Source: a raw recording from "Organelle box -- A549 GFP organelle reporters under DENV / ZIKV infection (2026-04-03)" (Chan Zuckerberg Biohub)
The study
Live A549 human lung adenocarcinoma cells, each well carrying one GFP-tagged organelle marker, were imaged in 3D every 6 h on a spinning-disk confocal in two uninfected wells, a Dengue-infected well and a Zika-infected well. The collection allows organelle markers to be compared across these conditions.

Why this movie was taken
It is one uninfected control field from well A3, one of 17 control fields with this marker (wells A3 and B3); nobody chose it for what it shows. Left: GFP-tagged PNPLA2, a marker for lipid droplets, as the archive's maximum projection, which may not span the full cell depth. Right: label-free phase of the same field, one plane, reconstructed from brightfield. Both panels are grey. Scale 0.352 µm per pixel. There are only 4 frames, at 0, 6, 12 and 18 h after the first, so cells can move, divide or detach unseen between them. No virus was added here; in infected wells filming began a few hours after virus addition. GFP is shown with gamma 0.7 and fixed contrast; the brightest parts can saturate. Bleaching, drift and focus are not corrected.

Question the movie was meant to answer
Without virus, how do the PNPLA2-GFP signal and the cells look over 18 h, and what, if anything, changes?

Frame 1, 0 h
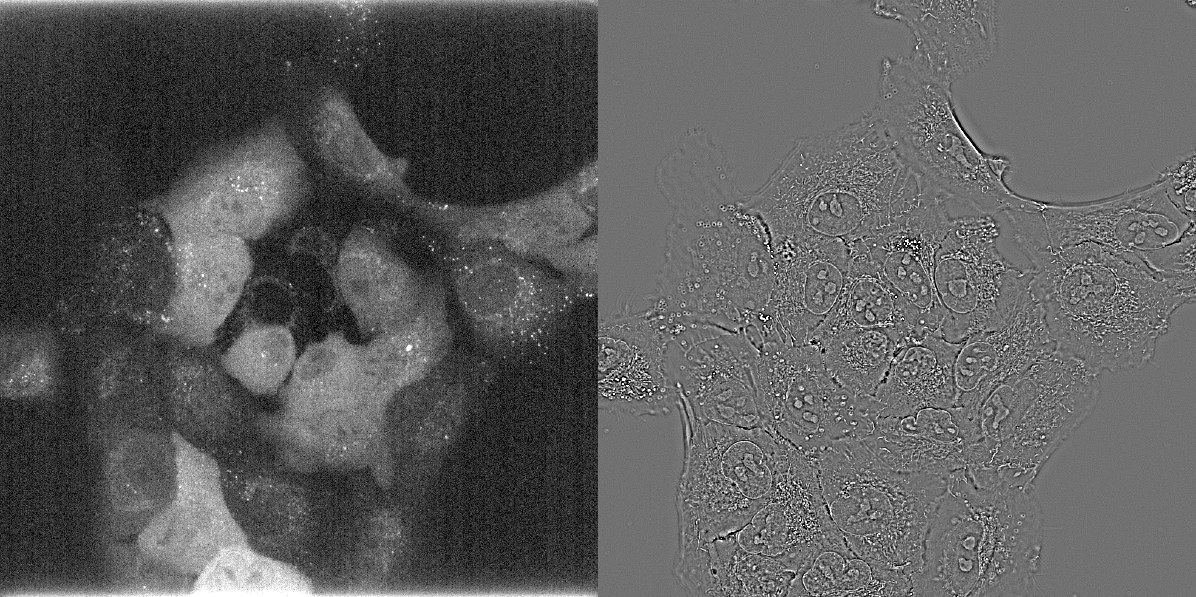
A549 cells form a flat epithelial island, with tightly apposed cells in the middle, thin lamellae at the free margins, and open substrate for spreading. PNPLA2 (ATGL) is the lipase that starts triglyceride breakdown. In other work it moves between a cytosolic/ER-associated pool and the lipid droplet surface, where ABHD5 activates it and G0S2 restrains it, releasing fatty acids for oxidation, signalling or membrane synthesis. Dengue and Zika are known to alter droplet metabolism, so this uninfected field shows how much marker and cell behaviour vary without virus.

At the start, the cells differ greatly in PNPLA2-GFP: some are filled with diffuse marker while touching neighbours are nearly dark. This probably reflects unequal expression, although cell thickness also contributes. Small puncta, often clustered beside the nucleus or near cell borders, fit a droplet-bound pool, but dim cells carry them too, so diffuse level does not predict droplet labelling. In several bright cells the signal extends over the nucleus and spares nucleoli, suggesting some nuclear fusion protein or cleaved GFP. The faint perinuclear rims in the darkest cells could be ER-associated marker or autofluorescence.

The phase granules are not all droplets. Intact nuclei with prominent nucleoli and spread cells indicate a healthy interphase population, with no clear mitosis.

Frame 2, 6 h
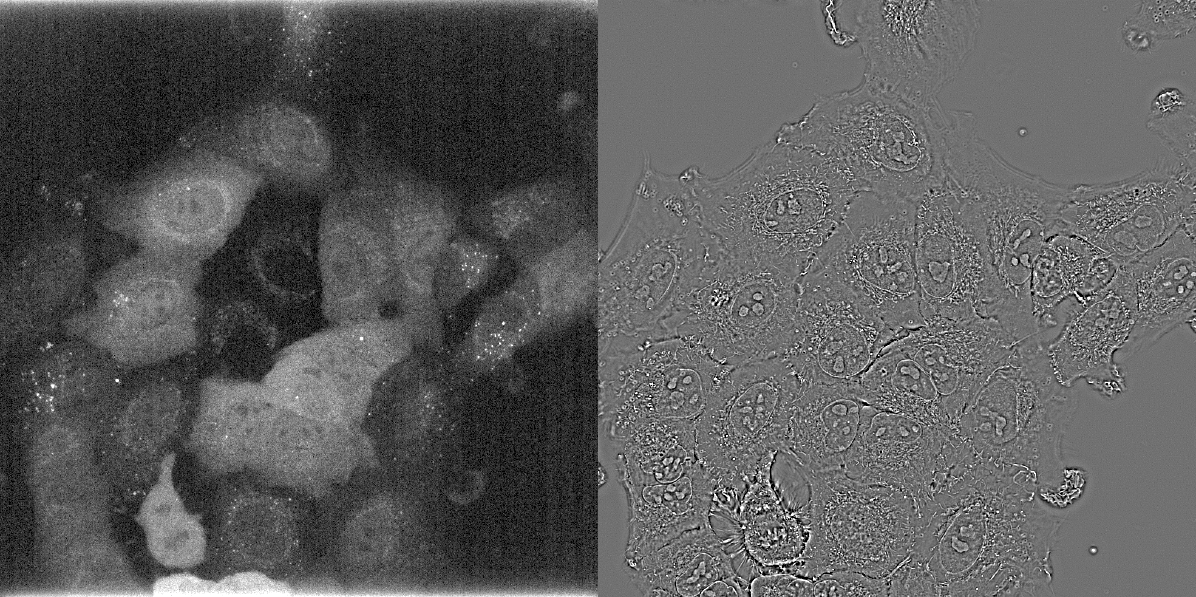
The island is spreading and rearranging: its cells crawl and change shape, and cover rises from about 59% to 68% of the field, yet the bright pair, the two dark cells and the bright central group still lie side by side. Cells now cover formerly bare substrate along one flank, while the opposite flank has retracted locally. There, two smaller puncta-rich cells lie where one large puncta-bearing cell was; they could be its daughters, but division within the gap was not seen, and a nearly unlabelled nucleus lies between them.

One bright cell has contracted from roughly 1,200 to 500 µm², with a tail, retraction fibres and gaps beside its neighbours. Its marker is excluded from two separate zones about 12 µm apart, on either side of a slight waist. That fits a cell late in division or just divided, with two chromosome masses or two new nuclei, although nucleoli could also look dark. Retraction fibres do not settle it, because in other work interphase cells also leave them as they round up (PMC10165398). Granular rounded bodies at the free edges may be remnants of dead cells or shed trailing edges.

PNPLA2-GFP stays mosaic, and bright puncta remain about as numerous as before, so there is no general shift between pools. Perinuclear rims now show in brighter cells too, fitting ER or nuclear-envelope marker. The bright pair has dimmed by a quarter to a third while the central cells have not, which argues for flatter cells rather than bleaching.

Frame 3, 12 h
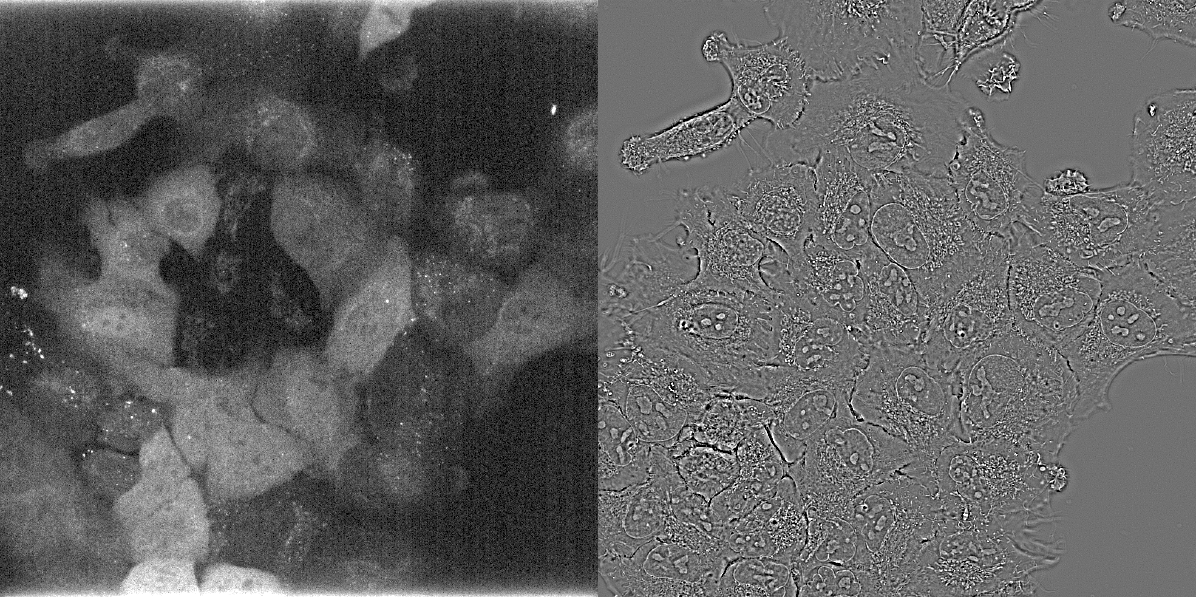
The epithelium keeps spreading, now over about 77% of the field, and is probably proliferating. Where two nearly unlabelled cells lay among brighter neighbours at 6 h, about four smaller nuclei now sit in one dark patch, each with faint perinuclear signal. Two unseen divisions would explain this, with daughters inheriting weak PNPLA2-GFP expression, though dark cells could also have migrated in.

The contracted cell is no longer there. Its neighbourhood now holds similarly bright, spread cytoplasm with two sets of nucleoli, divided by a faint border. Two respread daughters are the simplest reading, so the earlier contraction was most likely division rather than lasting stress, although the division itself fell within the gap. At the opposite free edge, two compact, elongated cells now extend onto open substrate. Their tips carry the same granular knobs as the bodies along the margins, so some of those bodies may be shed cell edges rather than dead cells. A thin, concave margin spans cells on another flank.

The diffuse mosaic persists, and the large central bright cells are as bright as before. The bright puncta are fewer, falling from about 90 to 56, with most of the loss on the flank that held the puncta-rich cells at 6 h; another flank keeps its share. Lipolysis, movement of those cells or a change of focal depth could each remove them. The marker shows no population-wide shift towards droplets.

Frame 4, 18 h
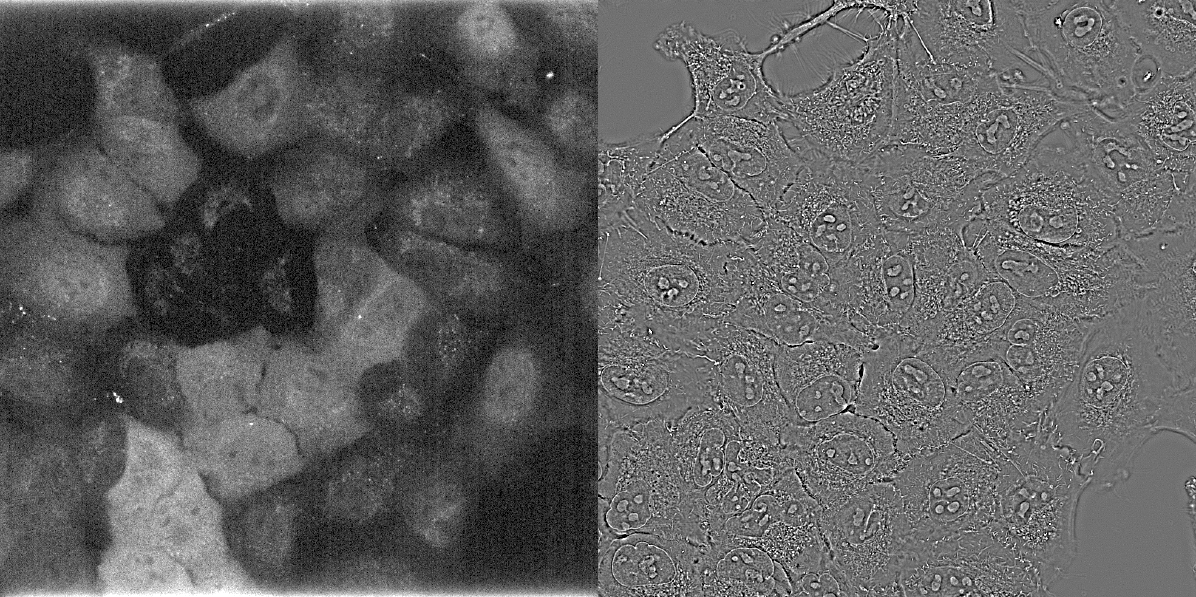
The control epithelium is closing its free space by migration and probably proliferation: cells now cover about 88% of the field. They occupy most of the gap beyond the upper flank and have narrowed the lower one. At the remaining edge, a cell stays tethered to its neighbours by a thick strand and fine fibres, probably adhesions stretched as they moved apart. Beside the dark patch, cells of comparable brightness lie in pairs with close nuclei and a thin shared border, suggesting unseen divisions, although a neighbour could have moved alongside. The two bright cells at the site of the earlier contraction remain paired, and their border is now distinct, which supports division there.

The dark patch keeps about four nuclei, and its diffuse PNPLA2-GFP cannot be told from cell-free background, which favours stable weak expression over transient loss. Its perinuclear signal is clumped, one forming a crescent beside a nucleus, fitting ER-associated marker, clustered small droplets or autofluorescence.

Bright puncta have thinned further, from about 56 to 34, while the diffuse marker in the central cells has changed little, so bleaching alone is unlikely to explain the loss; lipolysis, movement or focus could. Without virus, then, 18 h brings crowding and rearrangement, while the PNPLA2-GFP mosaic persists with fewer bright puncta rather than a move onto droplets.

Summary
PNPLA2 (ATGL) is known from other work to move between the cytosol, ER and droplet surface, where it starts triglyceride breakdown. Its GFP fusion here shows a strong diffuse pool in some A549 cells, almost none in others, and puncta in only a subset. In all four frames the bright puncta tend to sit on refractile granules, as expected if many mark droplets. At 0 h the cells form a spread island covering about 59% of the field. By 6 h they have crawled and spread, and one bright cell has contracted, leaving retraction fibres and holding two separate zones without marker. By 12 h two similarly bright cells with a faint border lie there, a border that is distinct by 18 h, so the contraction was most likely a division. About four nuclei occupy a dark patch at 12 h that held about two at 6 h. By 18 h cells cover about 88% of the field, through migration, arrival from outside and probably division. Rounded granular bodies at 6 and 12 h may be dead cells or shed cell edges. The expression mosaic lasts throughout, while bright puncta fall from about 100 to 34, mostly after 6 h.

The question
The movie answers this partly. Without virus, cells stay mostly spread with intact nuclei, and the PNPLA2-GFP mosaic persists. Two things change clearly: cells cover more of the substrate, and bright puncta become fewer. The mean marker signal over cells shows no steady fall, so bleaching is an unlikely sole cause of the puncta loss. Three other control fields from two wells also fill in, but their bright puncta fall less, by about 7 to 30% against about 60% here, so much of the loss in this field may be local. Droplet loss, cell exchange, focus or the limited projection could explain it. No population-wide move onto droplets is evident. Division and death are inferred across 6 h gaps, and a few fields from two wells cannot set the normal range for comparison with infection.

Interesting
First, similarly labelled cells form patches: the dark group grows from about two nuclei at 6 h to about four at 12 and 18 h, and the contracted bright cell gives way to a bright pair. Expression may be inherited through division, for example by transgene silencing or variable editing. I am moderately confident; frequent imaging with lineage tracking, then genotyping sorted bright and dark cells, would test it.

Second, puncta and diffuse level appear uncoupled, since dim cells can carry many puncta. Droplet content, or ABHD5, may determine recruitment more than PNPLA2 amount. G0S2 may matter less, because it is reported methylated and silenced in non-small-cell lung cancer, and added G0S2 binds ATGL and preserves triglyceride in A549 cells (PMC4695060). Confidence is low to moderate; a neutral-lipid dye, oleate loading, ABHD5 knockdown and G0S2 re-expression would test it.

Third, bright puncta thin out as cells crowd, and several cells show perinuclear or mesh-like signal instead. Cells may be consuming stored lipid as density rises or medium is depleted, leaving more ER-associated marker. The other control fields agree only weakly. Confidence is low; counting puncta per cell across all control fields, varying density and medium, and adding an ATGL inhibitor and an ER marker would test it. Unlabelled cells would check autofluorescence.

